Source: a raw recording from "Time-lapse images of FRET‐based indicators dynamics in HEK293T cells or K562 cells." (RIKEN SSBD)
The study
Clustered protocadherins are cell-surface adhesion proteins involved in neuronal self-recognition. The dataset tests FRET-based indicators of protocadherin binding between cells, comparing original with optimized linkers and matched with mismatched protocadherin pairs.

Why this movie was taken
It is one of several recordings of the matched γB2-γB2 pair with optimized linkers. Two separately transfected HEK293T populations were mixed and imaged live 24 h later: one expresses mouse γB2 with the donor mTurquoise2 in EC1, the other γB2 with the acceptor Venus in EC5; both lack the intracellular domain. Single-plane confocal, 60x. Both panels show the same 27.6 x 7.2 µm field: top, cyan, donor (405 nm excitation); bottom, yellow, acceptor excited directly at 515 nm (not a FRET channel). 60 frames, about 1.04 s apart, 0 to 61.2 s. Between frames 10 (9.3 s) and 11 (10.4 s) a brief full-power 515 nm pulse was aimed at a 2.8 µm circle, not drawn, centred about 86% from the left and 67% from the top of each panel, to bleach Venus. Lightly smoothed, enlarged 3x (0.046 µm per pixel; raw 0.138), fixed contrast per channel, no drift or fading correction. Temperature unknown.

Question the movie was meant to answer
Does donor or acceptor signal at the contact change after the pulse, where, and how does it behave afterwards?

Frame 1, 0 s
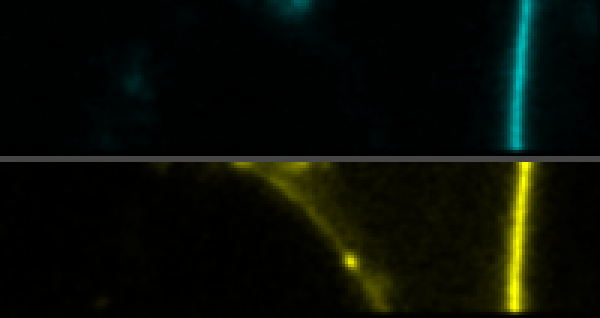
Two HEK293T cells are held together here by γB2 protocadherin. In structural studies of clustered protocadherins, matching molecules on opposing cells bind antiparallel through EC1-EC4, and these trans pairs combine with cis dimers into a zipper-like lattice (PMC8901172). That geometry should bring mTurquoise2 in EC1 of one cell's γB2 close to Venus in EC5 of its partner, so that the donor passes energy to the acceptor and is dimmed.

γB2 from both populations is already concentrated at the contact, where donor and Venus follow the same narrow line. The Venus cell probably lies between this junction and the sloping membrane to its left, since faint Venus fills that space. Its free membrane is about four times dimmer than the junction, apart from one bright spot, perhaps a vesicle or cluster. This suggests that trans binding traps γB2 at the contact. The partner's membrane should add no Venus there, but folding, or a junction standing more upright through the focal plane than the free membrane, could add some signal. The donor cell would then lie on the far side, where there is a faint donor haze; two dim donor patches on the Venus cell's free side probably belong to other cells.

Overlap alone does not prove FRET. The pulse will destroy Venus on part of this junction: if Venus was quenching the donor, mTurquoise2 should brighten just there. Any later Venus return would report γB2 exchange, and a lasting gap would suggest molecules held in place.

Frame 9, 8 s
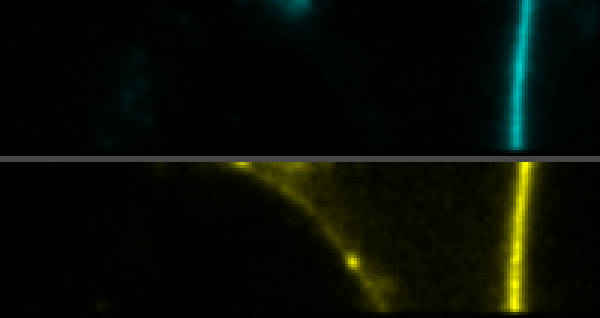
The contact holds steady before the pulse. Over these 8 s the γB2 line keeps its position and narrow width, and donor and Venus stay matched along it, so the two cells neither separate nor extend the contact. The bright Venus spot on the free membrane barely shifts, as expected if it is a cluster or vesicle tethered there. A steady line does not mean that its molecules are still: γB2 could be exchanging without changing the total, which only marking a subset by bleaching can reveal.

Venus becomes slightly dimmer along the junction, by roughly 1% per second with no local gap. This is more likely gradual photobleaching from imaging than loss of adhesion, and it matters because later Venus recovery must be judged against this decline. Junctional mTurquoise2 creeps up by about 4% over the same seconds. A small rise is what slow acceptor bleaching should cause if Venus is quenching the donor, but a slight focus change could do the same. The faint donor-channel patch far from the contact also fades, perhaps by bleaching or by leaving focus.

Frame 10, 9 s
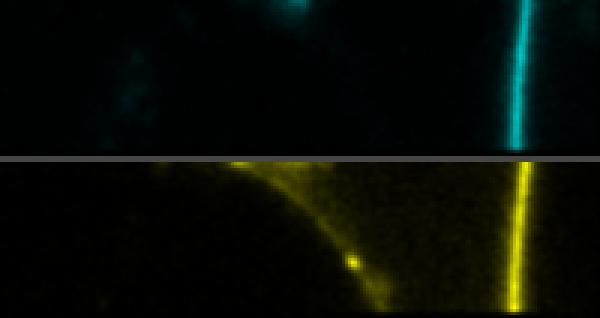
The γB2 contact does not visibly change in this last frame before the pulse. The matched mTurquoise2 and Venus lines hold their position, width and approximate brightness. The small bright patches of Venus along the junction differ between the two frames, but a one-second change of this size is within noise and does not show γB2 clusters moving or forming.

This frame is therefore the baseline for the test. The pulse should hit roughly the middle-to-lower part of the visible junction, leaving Venus-bearing γB2 above it, and a shorter stretch below, as less bleached references in the same contact. Those stretches should reveal ongoing imaging loss and could also supply fresh γB2 by lateral diffusion. The junctional donor is only a few percent above its starting level, so if Venus is quenching it, a much larger rise confined to the targeted stretch would stand out in the next frame.

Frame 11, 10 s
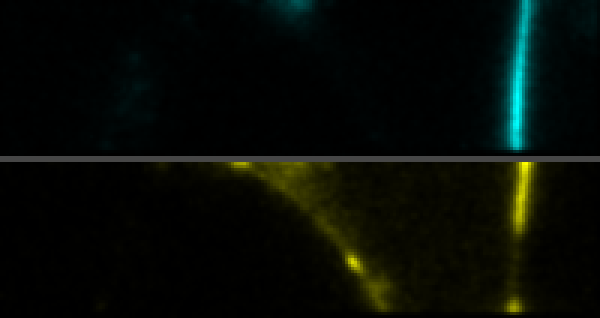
The pulse destroys about 85% of the Venus along roughly 3.4 µm of junction, and mTurquoise2 brightens there by about 40% within the same one-second interval. This is the signature of lost FRET: with its acceptor gone, the donor emits energy it had been passing on. Because the two fluorophores were expressed in separate cells, and this type of pair transfers half its energy at about 6 nm (PMC5607329), it supports γB2 binding in trans, holding EC1 of one cell within roughly 10 nm of EC5 on the other. Venus photoconverting into a cyan-emitting product is an alternative (reported for YFP, though disputed; PMC3072413). It is unlikely to explain most of the rise, since contacts with the original linkers lose as much Venus to this pulse yet gain only about 15% donor.

The membranes have not separated, since the donor line stays continuous and in place. Venus keeps more than 90% of its level well above the gap, where the donor hardly changes. The short stretch below is not spared: it loses about 40% of its Venus, and its donor rises by nearly 20%, an intermediate loss with an intermediate gain. The gap's edges are fairly sharp, so little γB2 has yet mixed across them. The faint Venus left inside is probably incomplete bleaching, though slight early re-entry is possible.

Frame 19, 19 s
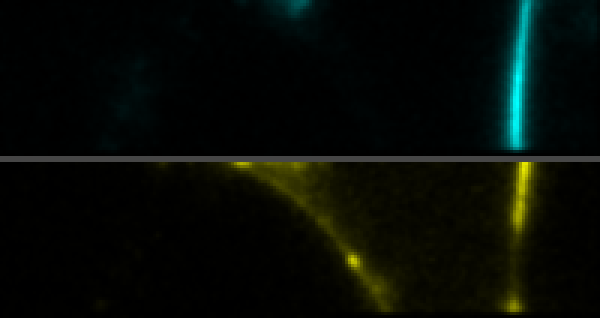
The junctional γB2 barely exchanges over these 9 s. The Venus gap stays open at nearly full length and mTurquoise2 stays bright along the same stretch, as expected if few unbleached acceptors arrive to quench it again. A membrane protein diffusing at a typical 0.1 µm²/s would spread more than 1 µm in this time, enough to blur much of a gap about 3.4 µm long. Here the upper edge has softened slightly at most, and the short Venus remnant below has dimmed a little. That could be slight local mixing, but continued imaging bleaching could also dim the remnant.

Trans binding, perhaps reinforced by a cis-trans lattice, may hold γB2 in place. Cytoplasmic anchoring through its own tail cannot explain this, because that domain is missing. The movie does not test the cause: no free membrane is bleached for comparison, and in HEK293 contacts LI-cadherin, which lacks firm cytoplasmic links, diffuses at 0.12 µm²/s while engaged in trans (PMC3478510), so trans binding need not immobilize a protein. The lasting donor rise shows that acceptors have not been replaced; it does not show whether individual trans bonds persist, and a stable Venus photoproduct would look similar.

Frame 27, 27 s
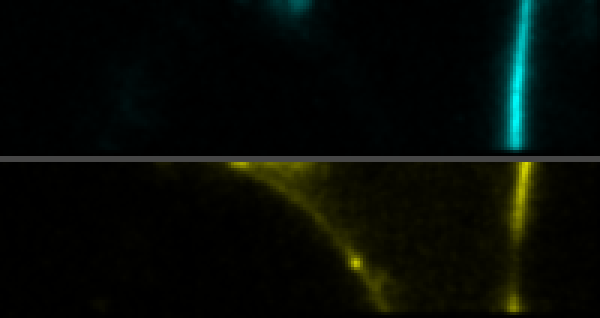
ΓB2 at the contact remains largely immobile about 17 s after the pulse, but the first slow mixing is now visible. The Venus gap is still open, with only a faint line inside it, and mTurquoise2 stays about 40% above its starting level along the same stretch, so the bleached acceptors there have mostly not been replaced. Venus tapers more gradually into the gap from above: the edge has spread by roughly 0.3-0.4 µm since the pulse, much less than free diffusion at the rate used earlier would give. This points to slow exchange at the edges of a trapped population, not rapid delivery from the free membrane or by secretion, which could refill the gap's middle.

The unbleached Venus above the gap dims, and it dims more beside the gap than farther away. Imaging bleaching should be even along the contact, so the extra loss near the edge is probably bleached γB2 moving out as bright γB2 moves in.

The bright Venus spot shifts by less than 0.1 µm while the junction stays in place, and it begins to dim. That could be a cluster or vesicle leaving focus, or slight movement of the membrane itself.

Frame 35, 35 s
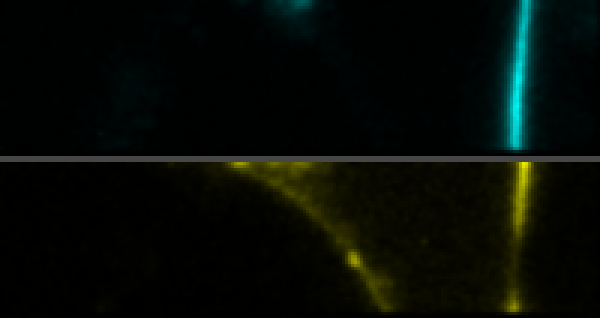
The γB2 contact keeps exchanging slowly at the edges of the gap, about 25 s after the pulse. The Venus gap remains open with only a faint line across it, but its upper edge is broader again, with a total spread of roughly 0.45 µm, and Venus keeps falling fastest just above it. Free diffusion at the rate used earlier would by now have carried γB2 about 2 µm, enough to fill much of the gap, so the protein is slowed at the contact although not fixed. mTurquoise2 beside the gap is still about 38% above its starting level, slightly below its early peak. Venus in the middle of the gap has not risen, so this first small decline is as likely donor bleaching as renewed quenching.

Slow movement is shown directly only for the Venus cell's γB2. Donor γB2 could still move or swap partners unseen, because any molecule binding a bleached partner would also be unquenched.

The bright Venus spot moves about 0.1 µm up the free membrane while the junction stays still, and it continues to dim. It is probably a cluster or vesicle carried by a membrane that is shifting locally and partly leaving focus.

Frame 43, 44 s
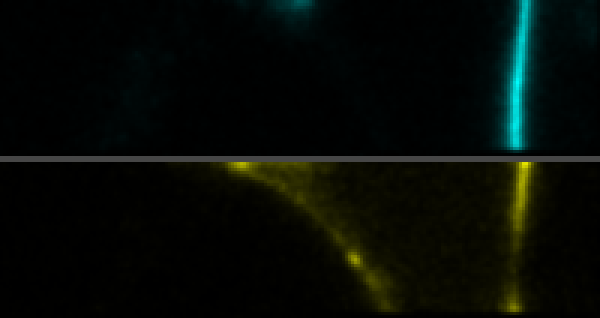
ΓB2 at the contact stays largely trapped about 34 s after the pulse. The Venus gap keeps a faint interior, near 15% of its original level, so bleached acceptors in its middle are still not being replaced in visible numbers. The upper Venus edge has now spread by about 0.5 µm in all. That gives an apparent diffusion coefficient of a few thousandths of a µm²/s, well over tenfold below that of a typical free membrane protein. It is a rough estimate, since frame-to-frame flicker is large and imaging bleaching also dims the Venus above the gap.

mTurquoise2 stays brightest beside the gap, but its excess has fallen from a little over 40% to about 33%. Venus has not returned to match, so re-quenching can explain only part of this at most. Bleaching of mTurquoise2 by imaging, or slow movement of the donor cell's own γB2, would also lower it. Above the gap the donor instead rises slowly as Venus there is lost, as FRET predicts.

The bright Venus spot on the free membrane moves less than 0.1 µm, but it has lost about a third of its brightness since 19 s. This fits a tethered cluster dispersing or leaving focus better than steady vesicle transport.

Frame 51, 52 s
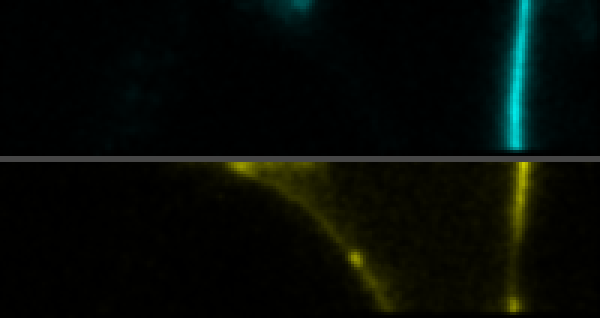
ΓB2 at the contact continues to mix only at the edges, about 42 s after the pulse. The Venus gap keeps its faint interior line. The short Venus stretch below varies from frame to frame, so its shape alone does not show γB2 moving in. The taper from above does: averaged over several seconds, it has lengthened steadily and its spread since the pulse now exceeds half a micrometre. mTurquoise2 is still brightest beside the gap, about 30% above its starting level, so part of the early rise has been lost without a matching Venus return.

A shortage of unbleached γB2 could also keep a gap open, since the free membrane carries little Venus. That cannot be the whole explanation here: the junction just above the gap is rich in Venus, yet little of it spreads down. The limit is therefore probably mobility within the contact, as expected for trans-bound molecules, perhaps linked into a lattice.

The bright Venus spot stays in place on the free membrane and no longer dims, again favouring a tethered cluster.

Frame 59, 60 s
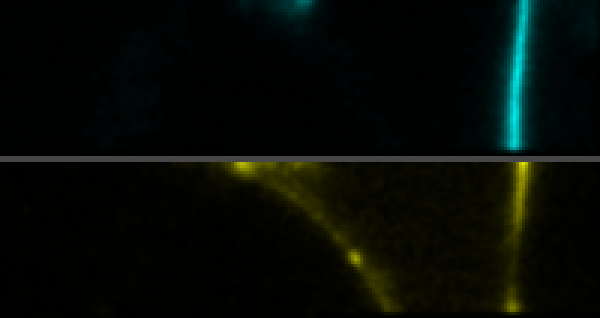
ΓB2 at the contact remains largely in place about 50 s after the pulse, with slow mixing at the gap's edges. The middle of the gap still holds only about 15% of its Venus. The upper tail reaches roughly half a micrometre further than just after the pulse, and Venus has fallen by about 40% beside the gap but only about 20% at the far end of the contact, close to the loss on free membrane. Together these fit an apparent diffusion coefficient near 0.006 µm²/s. The lower tail comes and goes too much to measure.

mTurquoise2 beside the gap is still about 25% above its starting level, but roughly half of the initial rise has gone. Because Venus has barely returned there, donor bleaching or movement of donor γB2 is a likelier cause than renewed quenching alone. The donor above the gap, meanwhile, is about 10% brighter than at the start, in step with its own Venus loss.

The result is a local donor rise matched to a local acceptor loss. That supports FRET across bound γB2 pairs, with some photoproduct not excluded. Slow exchange probably reflects trans binding and perhaps a lattice, in which molecules could let go and rebind to neighbours without travelling far. Bleaching γB2 on the free membrane, which this pulse did not target, would show whether the contact itself imposes this slowness.

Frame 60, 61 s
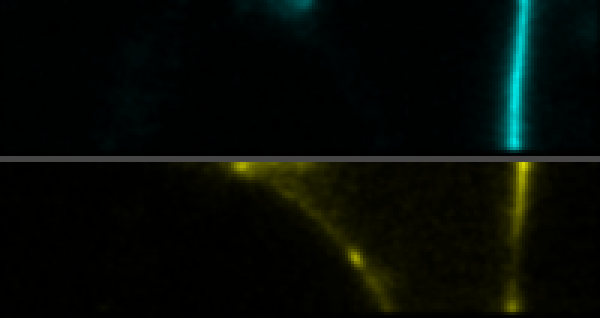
ΓB2 at the contact does not visibly rearrange in this last second, and the movie ends with the bleached stretch still largely unfilled about 51 s after the pulse. The Venus tail entering the gap from above changes shape slightly, losing a small sideways bulge seen at 60 s. That bulge is flicker, but the longer taper itself persists and reflects slow mixing. mTurquoise2 is still brighter beside the gap than before the pulse, at about half of its initial rise.

Most bleached γB2 on the Venus cell has therefore not been replaced within a minute, probably because trans binding slows its movement along the junction. Slower turnover, by endocytosis and delivery of new protein over many minutes, would lie beyond this recording. Whether single trans bonds last that long remains unknown, since molecules could rebind locally without altering either signal.

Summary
Two HEK293T cells are joined by γB2 protocadherin, concentrated in one narrow junction (0-9 s), where mTurquoise2 on one cell's γB2 and Venus on the other's overlap. Trans binding of matched γB2 should bring the two close enough for Venus to quench the donor. The pulse destroyed about 85% of Venus along roughly 3.4 µm of junction, and by the next frame (10 s) mTurquoise2 had brightened by about 40% along that stretch while the membranes stayed joined.

From 10 to 61 s the middle of the Venus gap kept only a faint line, near 15% of the original. The upper edge broadened slowly, by about half a micrometre, and Venus above it fell fastest next to the gap. Both fit slow mixing at about 0.006 µm²/s. Most γB2 on the Venus cell thus stayed near its place, probably held by trans binding. The donor beside the gap stayed high until about 27 s, then declined and had lost about half of its rise by the end. Imaging also dimmed Venus gradually, by about 20% at the far end of the junction after the pulse.

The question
Yes: both signals change at the contact. Between 9 and 10 s Venus falls sharply in the targeted stretch and mTurquoise2 rises there, with little change well above. The short stretch below was partly bleached, losing about 40% of its Venus, and its donor rose by nearly 20%. Afterwards Venus does not refill the middle of the gap. The donor rise persists only in part, from a little over 40% to about 25%. Without matching Venus return, this decline is not clear re-quenching; donor bleaching or donor γB2 movement may explain it. Other contacts of the same pair differ: one kept its full donor rise, others lost some.

The movie answers where and how the signals change clearly for this one contact. FRET between γB2 molecules bound in trans is the best explanation. In two recordings with the original linkers, the same pulse removed as much Venus but raised the donor by only about 15%, so a Venus photoproduct is unlikely to make up most of the rise here, although a smaller contribution is not excluded. The mismatched pair and a Venus-only bleach are the needed controls.

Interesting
1. Venus-cell γB2 moves very slowly at the contact although its intracellular domain is missing. Extracellular binding, perhaps a cis-trans lattice, may be enough to slow it. I am confident of slow refilling, less so of the cause: LI-cadherin, which lacks firm cytoplasmic links, moves about twentyfold faster in HEK293 contacts (PMC3478510), and tailless E-cadherin was not slowed by its cis and trans contacts (PMC4728362). If binding is the cause, γB2 behaves differently. Bleaching γB2 on free membrane, and testing cis-interface mutants at contacts, would separate these ideas.

2. γB2 is about four times brighter at the junction than on the Venus cell's free membrane. Binding may trap molecules that diffuse in, leaving few outside. The enrichment is clear, though membrane folding or tilt could add some; the trapping is a guess. Imaging new contacts form beside an inert membrane marker would test it.

3. One bright Venus spot remains at the free membrane throughout, shifting about 0.25 µm as the membrane itself changes shape slightly. It lost about a third of its brightness between 19 and 44 s, then held steady. It could be a tethered γB2 cluster or a docked vesicle, partly dispersing or leaving focus; I cannot tell which. Endocytic markers, or surface labelling of γB2 in unpermeabilized cells, would distinguish them.

